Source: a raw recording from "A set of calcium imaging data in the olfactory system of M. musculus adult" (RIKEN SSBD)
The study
In vivo two-photon GCaMP imaging of sensory neuron cell bodies, their axon terminals in olfactory bulb glomeruli, and mitral/tufted cells, comparing activity under different nasal airflows (natural breathing, artificial sniffing, continuous flow) and during odors at several dilutions.

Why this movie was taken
One trial of a series pairing octylamine 1:100 with continuous or periodic airflow; this one is continuous (inferred from file labels; the odor itself may be pulsed). The signal is attributed to mitral/tufted cells, probably dendrites in glomeruli (inferred). GCaMP brightens as calcium rises; variant not recorded. Both panels show the same 509 x 24 µm strip, 0.66 µm per pixel. Top: fluorescence in gray, lightly smoothed. Bottom: dF/F against the 47-52 s mean, 4 µm blur; black no change, red +30%, yellow +80%, white +150% or more, blue -25%, cyan -50%. 207 frames, 0.106 s apart, each the mean of 3 scans, cover 47.0-68.8 s of a 76 s recording. Stimulus times are not recorded; onset near 54 s is inferred from sampled trials of the series. There is no motion or bleaching correction or breathing trace, and detector offset is not subtracted.

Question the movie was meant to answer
Does fluorescence along the strip change around the presumed odor time under continuous airflow, and if so where, when and in which direction?

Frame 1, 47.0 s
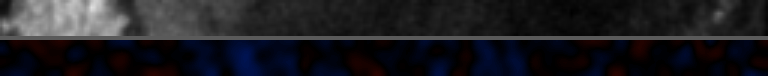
The strip probably crosses several glomeruli of the olfactory bulb, where axons of sensory neurons expressing the same odorant receptor release glutamate onto the apical dendrites of mitral and tufted cells. GCaMP in those output neurons reports calcium entering through glutamate receptors and voltage-gated channels as the dendrites depolarise. Periglomerular and short-axon cells release GABA onto the same tuft and onto the sensory terminals, so an odor can raise calcium in one glomerulus and lower it in another. In a breathing mouse each inhalation delivers odor and also mechanically stimulates some sensory neurons, giving the bulb a rhythm. Continuous airflow should remove much of that pulsing, so the trial tests what octylamine does to output neurons without it.

At 47.0 s, before the presumed odor, the tissue is at rest. One densely labelled, sharply bounded region about 80 µm wide, the size of a mouse glomerulus, probably holds a mitral/tufted tuft; its dimmer neighbour may be another with less indicator or lying out of focus. Resting brightness mixes indicator amount, focus and calcium, so it does not rank activity. The dF/F shows only weak, scattered rises and dips, the dips mostly in dim tissue where noise weighs more, so no glomerulus is clearly responding.

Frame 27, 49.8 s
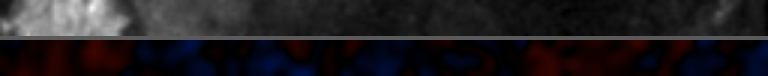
Before the presumed odor, the output neurons' resting calcium fluctuates without settling at a new level. At 47.4 s the densely labelled glomerulus dims almost throughout, by about 13%, while its neighbour barely changes; by 47.9 s it has recovered. The neighbour brightens by about 8% at 48.0 s, mostly within its own territory, but falls slightly below baseline within 0.2 s. A second brief rise follows at 49.1 s. Its outline supports the earlier guess that it is a second glomerulus.

Mitral and tufted cells of one glomerulus share sensory input and are coupled electrically and by glutamate spillover, so their tufts can fluctuate together. The 47.4 s dip, however, comes with a tissue displacement of about 1 µm and a blurred match to the tuft's usual texture, so movement explains it at least as well as a lull in input or periglomerular inhibition. No breathing rhythm is evident. The first glomerulus is only 5-7% up at 49.3-49.5 s and nearly back by 49.8 s, so an odor response must be larger or last longer.

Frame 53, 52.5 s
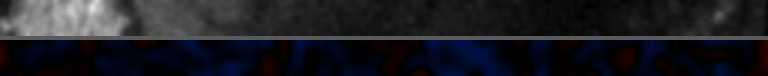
The output neurons still show only resting fluctuation, with no odor response. Around 50.1 s both glomeruli are slightly above baseline; by 50.7 s both have dipped, the densely labelled one by about 7%, while tissue farther along the strip stays mixed. The densely labelled tuft then swings the other way, to about 9% above baseline at 50.9-51.0 s, before slipping about 5% below at 51.2 and 51.6 s and returning near baseline by 52.1 s.

Swings in both directions suggest that this tuft holds some calcium at rest, probably from ongoing sensory input and spontaneous firing. Its dips, however, tend to fall in frames where its texture is blurred, so small focus shifts probably contribute, and a dip confined to this textured tuft is weak evidence for separate units. The swings show no regular rhythm. In the periodic-airflow trials of the same strip, the neighbour and the dim tissue beyond it pulse by roughly 10-20% every 0.6 s at rest; none of that appears here, as expected if steady flow removes the mechanical drive.

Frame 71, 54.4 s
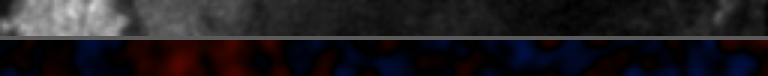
The output neurons show no distinct odor response yet, although the presumed onset near 54 s has just passed. The densely labelled glomerulus rises by about 5% at 52.9-53.0 s, dips by about 9% at 53.3-53.4 s, returns by 53.6 s, dips weakly again at 54.1-54.3 s and is near baseline at 54.4 s. Its neighbour goes from slightly below baseline to slightly above at 53.1 s, shares the first dip faintly, then brightens by 5-7% across most of its territory at 54.3-54.4 s.

That last rise could be the start of octylamine-driven glutamate input to one tuft, but it is no larger than the neighbour's brief resting rises, so only persistence or growth would separate it from resting activity. The dips reverse in about 0.3 s, quick for calcium clearance and GCaMP unbinding, so small tissue movements probably contribute, and inhibition or lost input should be read into them only loosely. Tissue farther along the strip stays mixed.

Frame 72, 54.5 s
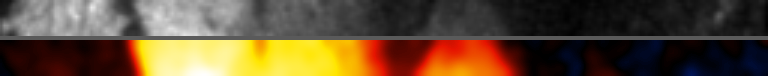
Octylamine has now probably reached the nose, and some glomeruli respond while others do not. In about 0.1 s, calcium rises in the neighbour's output-neuron tufts by roughly 100-140%. Dim tissue beyond it rises by about 80%, and a separate patch past a weakly changing gap rises by roughly 30-60%. The densely labelled glomerulus stays near baseline right up to their shared border, and the far end of the strip shows only scattered weak changes.

This border argues against tissue movement and fits odorant-receptor-specific input: sensory axons to the responding glomeruli probably release glutamate almost together, depolarising mitral/tufted tufts and opening calcium channels. The "tissue farther along" therefore probably holds at least one more glomerulus, perhaps two, that was hidden by low resting fluorescence. The neighbour's 5% rise at 54.4 s was no larger than its resting rises, so it cannot be counted as the start of this jump. No clear suppression accompanies it yet, so any lateral inhibition is either weak, later or not visible here.

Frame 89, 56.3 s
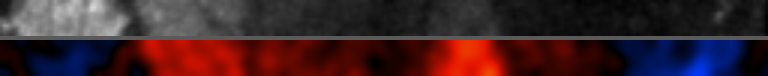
Octylamine drives the output neurons in bursts rather than a steady rise. Calcium in the three strongly responding tufts peaks near 54.6-54.7, 55.3 and 55.9-56.0 s. The dim tissue beyond the neighbour falls to about 15% after its first peak, but the neighbour itself stays above 100% until after its second, so its first two bursts fuse. The densely labelled glomerulus does respond: it follows the neighbour by about 0.15 s, rises roughly 65%, then about 40% and 30%, and ends slightly below baseline. The separate patch reaches about 135-140% each time.

The intervals of roughly 0.7 and 0.6 s come close to the 0.6 s artificial sniff of this series' periodic trials, and steady airflow gave no such rhythm at rest. Pulsed odor is therefore the simplest driver, though breathing or network bursting paced by external tufted cells could also produce it. The differing latencies and trends suggest receptor-specific input strength, with adaptation or periglomerular inhibition curbing the densely labelled tuft.

At the far end, a dip appears about 0.4-0.5 s after the first rise. By 56.3 s it averages about 10%, nears 25% at its core and hardly follows the bursts, possibly lateral inhibition, though signal there is low.

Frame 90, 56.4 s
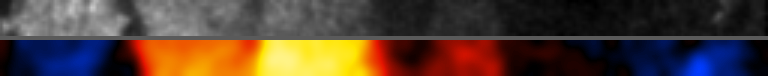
A new calcium burst begins, and it starts in only some glomeruli. Within about 0.1 s, output-neuron calcium in the dim tissue beyond the neighbour jumps from roughly 10-20% above baseline to about 80-120%, while the neighbour rises from about 20% to 50-60%. The jump fills a territory about 80 µm wide with steep edges on both sides, and raw fluorescence rises there too, so this tissue is most likely a third glomerulus with its own receptor input.

The separate patch meanwhile falls to about 20-30%, probably still decaying from its previous burst, and the densely labelled glomerulus stays roughly 10% below baseline. Such opposite changes are hard to explain by movement alone. As at 54.5 s, the middle two glomeruli lead the densely labelled one, which suggests shorter-latency or stronger octylamine input. Its dip could reflect periglomerular inhibition or simply a pause between bursts. The far-end dip persists.

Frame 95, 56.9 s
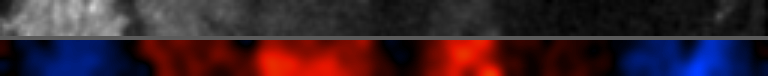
The responding glomeruli complete one full burst in a staggered order, as expected if each receives octylamine input with its own latency. The third glomerulus leads, peaking at 56.5 s near 130-150% alongside the neighbour. The separate patch starts about 0.1 s after the third and peaks at 56.6 s near 120-150%. The densely labelled glomerulus climbs from below baseline to only about 30% at 56.6 s. In other work, tufts respond at glomerulus-specific times within each sniff, probably reflecting receptor affinity and local inhibition. Staggered peaks argue against movement as the main cause.

Output-neuron calcium then falls everywhere, leaving the neighbour near 10-15% and the densely labelled tuft below baseline again. That tuft's earlier dip therefore looks more like a trough between bursts, perhaps deepened by periglomerular inhibition, than lasting suppression. The third glomerulus is already edging up at 56.9 s, possibly the next burst, which would keep the roughly 0.5-0.6 s rhythm. The far-end dip persists regardless.

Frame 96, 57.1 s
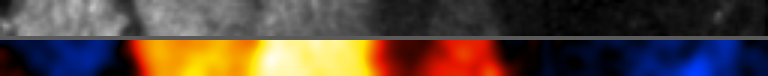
The next octylamine-driven burst has begun, and the output neurons recruit their glomeruli in a similar order to the last one. The third glomerulus's slight rise at 56.9 s was indeed the onset: its calcium climbs from about 20-25% to roughly 110-140% above baseline by 57.1 s, while the neighbour goes from 10-15% to about 60-80%. The separate patch stays near 30% and the densely labelled tuft remains about 10% below baseline, so both again lag.

A repeated order is what fixed, receptor-specific latencies would give, since sensory axons of each type would release glutamate at their own delay after each odor delivery. The roughly 0.6 s since the last burst keeps the rhythm; pulsed odor is the simplest driver, with breathing and network pacing not excluded. The densely labelled tuft stays low beside a strongly rising neighbour, which fits either periglomerular inhibition or input that has not yet arrived. The far-end dip persists through another burst onset.

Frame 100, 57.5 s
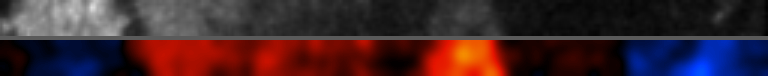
The output neurons finish another octylamine-driven burst, repeating the staggered order of the last one. The separate patch joins at 57.2 s, its calcium jumping from 30-40% to about 100-120% above baseline as the neighbour also peaks. The densely labelled tuft climbs last, to only about 30% at 57.3 s, and is below baseline again by 57.5 s. Its low start therefore fits late, weak input better than sustained inhibition, though periglomerular GABA may cut its burst short.

The third glomerulus leads and falls early, to about 15-20% by 57.5 s, whereas the patch still holds 35-50%. This offset suggests each glomerulus has its own drive window, with calcium cleared once glutamate release stops. The gap beside the patch rises to about 30% and falls too, probably from out-of-focus dendrites or scattered light.

The far-end dip persists and now has a sharp edge against tissue slightly above baseline. That would fit a separately suppressed glomerulus, but low signal keeps this tentative.

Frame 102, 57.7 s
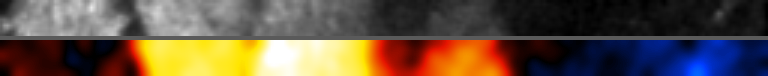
Another octylamine-driven burst begins, again led by the third glomerulus. At 57.6 s its output-neuron calcium has already risen to about 40-60% above baseline, while the neighbour and the separate patch are still falling and the densely labelled tuft sinks to roughly 10-15% below baseline. Rise and fall in adjacent territories at one moment point to separate receptor inputs rather than tissue movement.

By 57.7 s the third glomerulus reaches about 130-150% and the neighbour jumps from 10-15% to roughly 90-100%, probably as glutamate release from its own sensory axons depolarises its tufts. The patch climbs to about 50% and the densely labelled tuft returns to baseline, both a little further along than at the 57.1 s onset, though sampling every 0.1 s could explain that. The roughly 0.6 s rhythm holds, but its driver is not recorded.

The far-end dip persists. The tissue beside it, about 4-7% above baseline in the last four troughs, has slipped just below baseline at this onset, which blurs the dip's edge. That tissue therefore seems to follow a weak, late cycle of its own, or to receive scattered signal.

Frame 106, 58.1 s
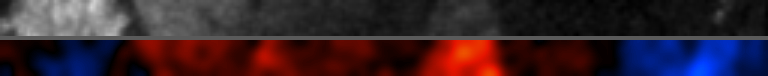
The output neurons complete this octylamine burst in the same sequence as the previous two. As calcium in the third glomerulus starts to fall at 57.8 s, the neighbour peaks near 110-130% above baseline and the separate patch reaches about 120%. The densely labelled tuft jumps to only 30-35%, holds for about 0.1 s, then drops below baseline by 58.1 s. The patch again decays last, still near 30% while the others are near 10%.

Peak heights now change little from burst to burst, though the patch has eased from about 140% to 110-120%. The densely labelled tuft, which began near 65%, has settled near 30%, probably because receptor adaptation or presynaptic GABA inhibition of its sensory axons reached a steady level early.

At the far end, the sharp edge of the dip returns in the trough, as at 57.5 s: tissue beside it rises weakly and late in each cycle, to about 5% above baseline here, while a roughly glomerulus-sized zone stays low. Suppression remains possible, but the signal there is weak.

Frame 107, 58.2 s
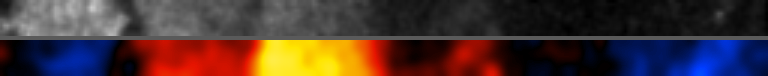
The third glomerulus opens the next octylamine burst, its output-neuron calcium jumping from about 10% to roughly 70-95% above baseline in one 0.1 s step, while the neighbour rises only to about 25%. The separate patch is still clearing calcium, down from about 30% to 15%, and the densely labelled tuft stays about 10% below baseline. The third glomerulus has now led six bursts in a row, every one since the first, by about 0.05 s over the neighbour, so its receptor input probably reaches threshold earliest in each cycle. Intervals of 0.60-0.61 s that vary by only about 0.01 s fit an external pacemaker. Odor pulses suit that better than breathing, which is usually less regular, though network pacing is not excluded.

Within the third glomerulus, the side facing the neighbour was slightly the warmer in the trough (about 15% against 10%) and is still the strongest now. Its tufts may receive stronger input there, or earlier input; one burst cannot separate these.

The far-end dip persists through this onset, again almost unlinked to the bursts.

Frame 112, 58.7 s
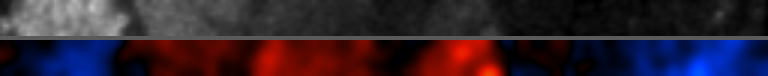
The output neurons complete a seventh octylamine burst in the usual staggered order. The third glomerulus peaks at 58.3 s, mostly near 120-150% above baseline. The neighbour has jumped to about 115% by then and holds this through 58.4 s, when the separate patch peaks near 115%. The densely labelled tuft again crosses from below baseline to only 30-40% at 58.4 s and is about 10% below by 58.7 s. Calcium rises within 0.1-0.2 s but takes about 0.3 s to fall, as expected if sensory glutamate release is brief and clearance slower.

The third glomerulus's side facing the neighbour stays strongest throughout, near 145-150% at its peak and still slightly higher, near 20%, at 58.7 s. Earlier input alone does not explain that; stronger local drive or less background dilution could. Denser labelling alone should largely cancel in dF/F.

Tissue between the patch and the far-end dip again rises weakly and late, around 58.5-58.6 s, while the dip persists.

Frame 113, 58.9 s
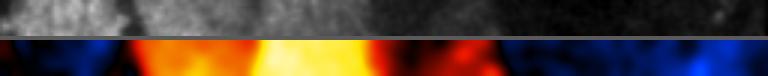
Octylamine-linked input starts an eighth burst, and the third glomerulus leads for the seventh time in a row, about 0.6 s after its last onset. Its output-neuron calcium climbs from about 15% to roughly 90-125% above baseline within 0.1 s, highest again toward the neighbour, which itself goes from about 10% to 50-60%. The separate patch has fallen back to about 20%, and the densely labelled tuft stays slightly below baseline.

Between the two leading glomeruli, a narrow rim is dimmer in raw signal and rises no more than the neighbour's own edge, about 50%, before calcium climbs steeply into the third glomerulus. It is probably the periglomerular shell, with few labelled tufts, which supports two separate receptor inputs.

Tissue between the patch and the far-end dip slips about 4% below baseline, as at 57.7 s. It probably follows a weak, late cycle, while the dip's core persists.

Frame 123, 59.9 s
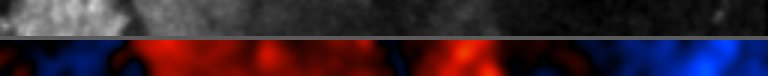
The output neurons complete the eighth octylamine burst and run through a ninth, with adaptation visible in only some glomeruli about 5 s into the response. Calcium in the neighbour and separate patch reaches about 100% above baseline at 59.1 s, while the third glomerulus is already falling. By 59.4 s the neighbour is down to about 10% and the densely labelled tuft is below baseline, yet the third glomerulus has turned up from about 20% to 35%, its next early onset, keeping the 0.6 s rhythm.

At 59.6 s the neighbour reaches about 130%, slightly above its recent peaks, while the densely labelled tuft again stops near 30%. The patch reaches only about 100%, against about 140% in its first bursts. Sensory drive to the two leaders therefore seems sustained, while the patch's input or release fades slowly. All territories are low again by 59.9 s.

The far-end dip stays fixed beside a small labelled structure through both bursts and has deepened gradually to about 20% at its core. It began within half a second of the odor response, which fits suppressed output neurons or lost sensory input better than steady bleaching. The tissue beside it continues its weak, late cycle.

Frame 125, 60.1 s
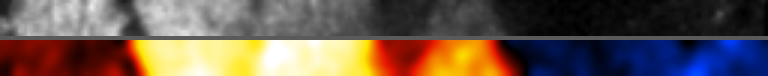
The third glomerulus opens a tenth octylamine burst, again about 0.6 s after the last. Its output-neuron calcium leaps from about 10-20% to roughly 70-85% above baseline by 60.0 s, while the neighbour only reaches 25-30%, the separate patch is still clearing calcium and the densely labelled tuft stays below baseline. By 60.1 s the neighbour has surged to about 110-130%, nearly matching the third glomerulus at 120-150%, the patch is back up to 60-80% and the densely labelled tuft is about 10% above baseline.

The neighbour's step of about 90% in 0.1 s suggests that its tufts depolarise almost together, probably through synchronous glutamate release from their sensory axons, helped by electrical coupling. The densely labelled tuft's weak gain, right up to a sharp border, still points to separate receptor input.

Tissue between the patch and the far-end dip again slips about 3-5% below baseline at a burst onset, as at 57.7 and 58.9 s. This supports its weak, late cycle, though scattered signal or dim out-of-focus dendrites could produce it as well as inhibition.

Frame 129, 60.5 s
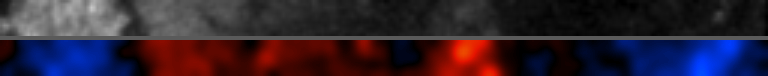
The output neurons end the tenth octylamine burst, each glomerulus shutting down on its own schedule. At 60.2 s calcium in the third glomerulus is already falling (about 90-110% above baseline) while the neighbour holds near 120-140% and the separate patch peaks at roughly 100-110%. By 60.5 s the first two are near 10-20% and the patch still keeps about 25%, again the last to clear.

The densely labelled tuft peaks near 30% at 60.2 s, then drops to about 13-15% below its pre-odor level within 0.3 s. Its swing is therefore about 45 points, so judging its drive from the peak alone understates it. The repeated undershoot suggests that its resting calcium is interrupted between bursts, perhaps by periglomerular GABA or afterhyperpolarisation. This textured tuft dimmed alone when the tissue shifted at 47.4 s, so a small focus shift may add to the undershoot.

Tissue beside the far-end dip rises to just above baseline at 60.3-60.4 s, supporting its weak, late cycle, while the dip persists.

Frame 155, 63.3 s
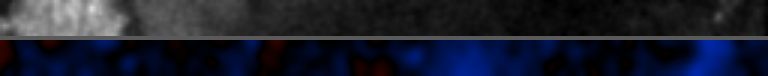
The octylamine response has ended, and the output neurons go through an after-suppression before returning toward rest. By 61.0 s calcium in every responding territory has fallen below its pre-odor level, the patch last. No further burst follows 60.5 s; calcium simply decays.

The neighbour's tuft sinks deepest, to about 25-30% below baseline at 61.4-62.0 s, then recovers by 63.3 s. The densely labelled tuft bottoms earlier, near 18% at 60.7-60.9 s, and is back by 62.2 s. The third glomerulus dips about 15% at 61.2 s, and the patch sinks later, to about 13%, and is still about 10% low. The neighbour's sharp borders argue against a focus shift. Adapted sensory axons probably release less glutamate, with afterhyperpolarisation or lingering periglomerular GABA adding to it.

The rhythm needed odor. In periodic-airflow trials of the strip it runs before and after odor as well, so here odor pulses are the likelier pacemaker. The far-end dip has halved since odor ended. The same dip starts with odor and recovers afterward in the repeat trial and both periodic trials, so drift or bleaching is unlikely. Lateral inhibition, lost sensory input or a blood-flow change could produce it; elsewhere, mitral/tufted suppression usually accompanied reduced glutamate input (PMC8059884).

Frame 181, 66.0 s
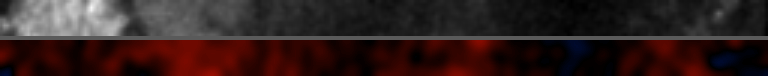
After the post-odor suppression, the neighbour's output neurons rebound above their pre-odor level. Near baseline at 63.7 s, their calcium is about 12% higher by 64.2 s and then ripples between roughly 11% and 25%, with crests at 64.5, 65.2 and 65.8 s, before easing to about 12-15% at 66.0 s. This is much weaker than the octylamine bursts. The ripples are too small and irregular to count as a continued burst rhythm. The rise stops near the border with the densely labelled glomerulus, which stays within its resting range, so movement is an unlikely cause. This tuft was also suppressed most deeply, so release from periglomerular inhibition or recovery of its sensory axons could explain it. A repeat continuous-airflow trial rebounds at the same time, which makes a chance upswing unlikely.

The separate patch returns from its lingering dip by about 65.6 s. At 66.0 s most of the strip is weakly above baseline, which could be shared input or a small focus change. The far-end dip has cleared since about 65.2 s, apart from a small remnant. Its recovery, at a similar pace in the repeat, fits a slow, reversible suppression linked to odor better than bleaching or drift.

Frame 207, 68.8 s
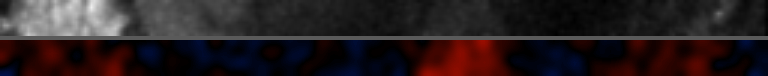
After odor, the output neurons go through slow, glomerulus-specific after-effects instead of bursting together. The neighbour's weak rebound flares for about 0.2 s to roughly 30% above its pre-odor level at 66.5 s, while the densely labelled tuft stays at baseline. It then falls to about 10-17% around 67 s and reaches baseline by 68.4 s. Meanwhile the separate patch continues a slow climb, from about 8% at 66.0 s to 20% at 68.4 s, and holds about 14% at 68.8 s within a steep-edged territory. The densely labelled tuft rises briefly by about 10% near 67.5 s. The third glomerulus, the leader during octylamine, stays near baseline.

A focus shift would not produce such local changes, so the widespread rise at 66.0 s probably had little to do with them. The brief flare could be a spontaneous burst amplified by external tufted cells and electrical coupling. The patch's rise began before the neighbour cleared its calcium and recurs in the other trials of the strip, so it is probably a late rebound from odor, perhaps waning periglomerular inhibition, rather than a chance event.

The far-end dip has gone; that tissue now sits about 5% above its pre-odor level, so it too overshoots as it recovers.

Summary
Sensory axons carrying one odorant receptor type converge on each glomerulus and excite mitral/tufted dendrites, while local interneurons can inhibit both. GCaMP, probably in those dendrites, reports the resulting calcium. From 47.0 to about 54.4 s, the strip showed only small resting fluctuations, some of them probably movement. At 54.5 s calcium jumped in the neighbour, the third glomerulus and the separate patch. The densely labelled glomerulus joined about 0.15 s later. Ten bursts followed until 60.5 s, 0.6 s apart after a first interval of 0.7 s. From the second burst the third glomerulus led the neighbour by about 0.05 s, and the patch rose about 0.1 s after the leader and cleared last. The densely labelled tuft gave about 65% at first, then about 30%, dropping below baseline between bursts; the patch faded from about 140% to 100%. This order probably reflects receptor-specific input shaped by local inhibition. By 61.0 s bursting had stopped. The neighbour sank about 26% at 61.4-62.0 s, rebounded from 64 s and flared to about 30% at 66.5 s. By 68.8 s only the patch stayed clearly raised.

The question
Yes, fluorescence changes around the presumed odor time; the movie answers where, when and in which direction, but only partly links this to odor and airflow. Against quiet frames at 47.0-54.4 s, four territories rise in bursts from 54.5 to 60.5 s: the third glomerulus, neighbour and patch strongly (57.7 s), the densely labelled one weakly. Troughs at 56.3 and 59.9 s show staggered decay. Decreases include that tuft's undershoots, the post-odor dips and a far-end dip that starts about 0.4 s after the response, lasts through the bursts and clears by about 65.2 s. A repeat continuous trial shows the same pattern. Two periodic-airflow trials add a 0.6 s rhythm before odor and after it, and drive the densely labelled tuft to 60-80% per burst. Continuous flow therefore probably removes an airflow-driven rhythm and leaves an odor-linked one. Without stimulus times, a breathing trace or an odor-free trial, octylamine remains the probable cause.

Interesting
1. Bursting persisted at about 1.65 Hz under nominally continuous airflow, varying by only about 0.01 s per cycle and only during odor. It matches the sniff period of the periodic trials, so odor pulsed by the same clock is the likeliest driver, with moderate confidence. Record breathing and odor concentration, then image sensory terminals while blocking glutamate receptors on the output neurons.

2. Neighbouring glomeruli repeated their timing order but differed in gain and adaptation. Receptor affinity and periglomerular inhibition could set this; in other work, latency differences already appear in the glutamate input (PMC8059884). I am fairly confident of the order, less so of gain, because resting brightness, near-saturated indicator and detector offset affect dF/F. Repeat with offset subtracted, faster scans, several dilutions and GABA blockers.

3. Suppression took different forms: the neighbour's post-odor dip and rebound, and the far-end dip that hardly followed the bursts. The first probably reflects adapted input, afterhyperpolarisation or GABA, with moderate confidence. The second recurs with odor in all four trials, so drift is unlikely; lateral inhibition, lost sensory input or blood flow could explain it, with low confidence. Test with a calcium-insensitive reference dye, blank trials, glutamate imaging and interneuron silencing.

